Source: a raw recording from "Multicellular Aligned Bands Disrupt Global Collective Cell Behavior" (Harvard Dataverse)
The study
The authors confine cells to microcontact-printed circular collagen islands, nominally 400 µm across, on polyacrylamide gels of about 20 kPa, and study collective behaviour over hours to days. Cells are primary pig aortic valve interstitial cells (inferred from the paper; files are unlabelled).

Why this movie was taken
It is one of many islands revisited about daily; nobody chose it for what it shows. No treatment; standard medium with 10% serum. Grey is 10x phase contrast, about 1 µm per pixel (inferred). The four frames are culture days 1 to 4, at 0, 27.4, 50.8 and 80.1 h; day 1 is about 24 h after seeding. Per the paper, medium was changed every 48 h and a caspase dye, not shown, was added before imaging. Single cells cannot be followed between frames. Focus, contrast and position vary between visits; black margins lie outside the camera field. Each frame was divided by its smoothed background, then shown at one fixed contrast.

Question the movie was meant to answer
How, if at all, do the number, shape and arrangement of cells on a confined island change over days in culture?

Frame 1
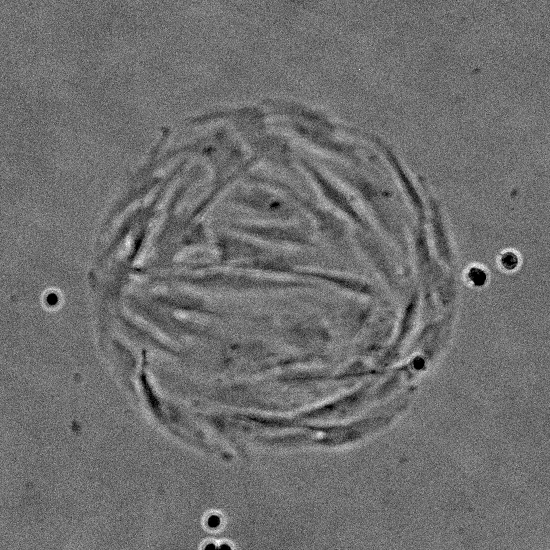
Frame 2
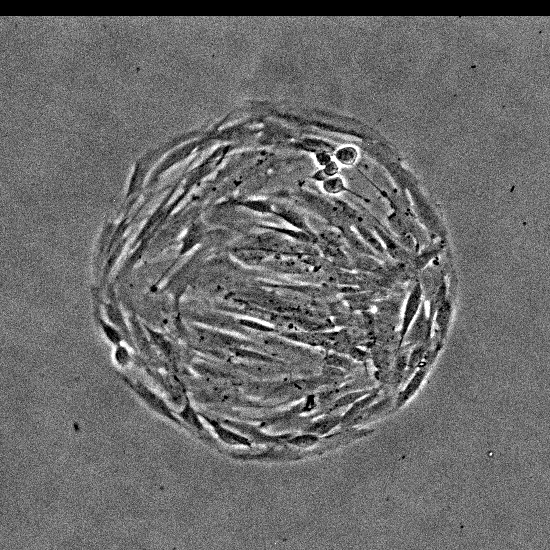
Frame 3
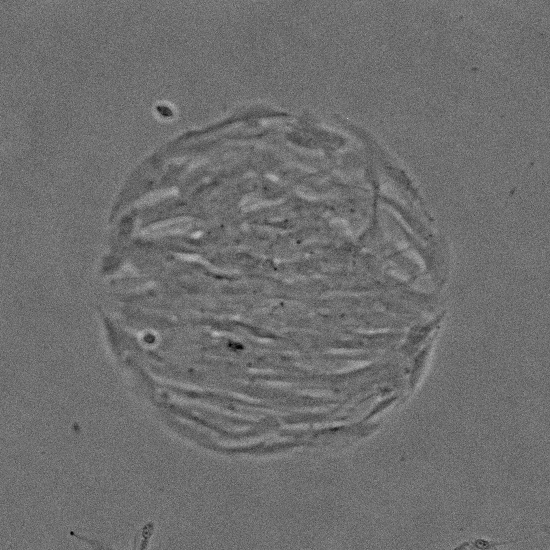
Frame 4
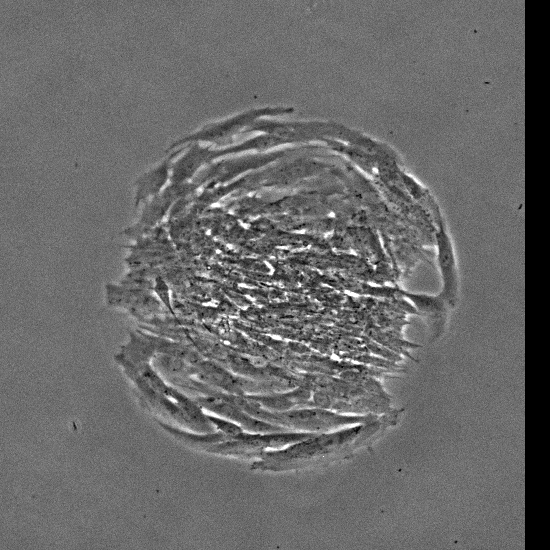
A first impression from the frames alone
One opening is enclosed: the core has parted from a rim cell that still holds the boundary. Seen: a spread rim cell still follows roughly the former boundary on the outer side of the upper right gap, and a thick strand joins it to the core, so the bare area is almost surrounded by cells. This differs from an outer edge simply sliding inward. Inference: failure may have begun inside the sheet, at the junction between edge-following and axis-aligned cells. The rim cell's attachment also argues that adhesive coating survives at least under it. Alternatively, the edge retracted first and a cell later bridged the opening.

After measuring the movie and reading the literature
A rim cell encloses one day-4 gap
On day 4 one end of a small patch of heart-valve cells has a little bare-looking hole, closed off on the outside by an edge cell that sits on the original border; daily pictures cannot tell whether the hole opened inside the sheet or was closed off afterwards.

The test that would decide how this gap formed, imaging between 51 and 80 h, cannot be run, and one measurement goes against an internal start. What is secure is the day-4 picture.

By day 4 the aligned core has drawn back from its right end. At the upper part of that end lies a pocket of about 25 by 22 um, surrounded by the core, by a long cell following the border and by a thick strand. Its closure is measured: the barrier to the outside is 13-16 grey levels, against 3-4 for two open bays beside it. It looks bare, but phase contrast and background division cannot prove that. The strand abuts the rim cell across a bright seam, so a junction is not shown.

After alignment on four background marks, the rim cell's outer edge lies 0-6.5 um inside the day-2 border. In the next sector, rim cells seen on days 2 and 3 are gone and the edge has moved in by about 35 um. The core is 10-20 um further back behind the closed pocket than in the open bay, by eye.

Measured closure occurs in 1 of 4 islands. By eye, 21-1 has a gap almost closed by two rim cells, and 10-2 has one that looks closed; the closure test fails to discriminate in 10-2, where a patch of open bay scores higher. 18-1 has only open bays. The 10-2 gap is also off that island's alignment axis, so a general link to band ends is not claimed.

Did the sheet fail from inside? On day 3 the edge at this site reads 8-14 um inside its day-2 position, more than at other upper-right sectors (2-4.5 um). That favours an edge that slipped first and was re-covered, unless defocus is to blame. The footprint of the later gap was bright but not smooth on day 3, so no bare precursor is supported. I hold core parting from an anchored edge cell at about 0.5, slip and re-covering at about 0.35. Tension, collagen and adhesion are untested; a cell on the border says nothing about the coating beneath the floor, and might rest on matrix it made.

The source paper could not be opened. From memory only, its abstract reports raised traction and detachment at band ends, which would make cell loss here expected. The nearest paper I opened, PMC10008632, shows smooth muscle sheets opening holes by their own contraction. PMC8478414 reports retraction of confined fibroblasts on soft substrates. What remains is a geometric detail, a border-holding cell closing a gap, which I did not find in the passages read.

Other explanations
1. The edge retracted first and a cell re-extended along the border, closing the bay. About 0.35. For: the day-3 edge reads inside both day 2 and day 4 at this site. Against: day 3 is defocused and low in contrast; cell movement was not seen.
2. The floor is a very thin lamella or thin spot, not bare. About 0.1. For: phase contrast cannot prove bare gel; smoothed SD is above background. Against: pixel noise near background, halo all round.
3. Local collagen loss or gel damage. About 0.04. For: cells left one side. Against: the rim cell and fan foot still sit there on day 4, though cell-made matrix could support them. Coating under the floor is untested.
4. Imaging or processing artefact. About 0.01. There is no projection or time averaging. Division by smoothed background can pull the floor's grey toward background and alter halos, so the grey match is weak evidence of bareness; it cannot make an outlined cell and strand.

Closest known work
Nearest: PMC10008632 (opened, passages read). Smooth muscle sheets open holes by their own contraction, modelled as brittle fracture then dewetting; cells spanning the hole tear off. Same: contractile cells, hole in a sheet, bridging cells. Differs: large flat sheets, time-lapse, clusters follow; no border-holding rim cell in the passages read. What is left as new is only the geometry: a printed-border cell enclosing the gap.
PMC8478414 (opened, passages read): rat fibroblast layers retract to pattern centres on soft substrates; radial edge alignment, no enclosed hole in the passages read.
PMC13469578 (opened, passages read): simulations, citing MDCK experiments, of spontaneous monolayer holes near nematic defects; epithelial, unconfined.
PMC11285874 (opened, passages read): aggregates on micropatterned gels protrude and retract at the border; cyclic, no enclosed hole in the passages read.

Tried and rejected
Brightness flood: could not separate gap from outside. Whole-island masks: bridged the bays. Flat-patch detector with loose threshold: flagged many cells. Day-3 precursor with rotation control: the gap's footprint is bright (7 of 72 positions brighter) but rough (56 of 72 smoother), so a smooth bare precursor is not supported. Barrier test across islands: works in this movie, fails to discriminate in 10-2. Edge finder: fails at some angles in frames 1 and 3. My first draft called the 10-2 gap measured as closed and the two core retreats similar; both are withdrawn. Single cells were not followed.

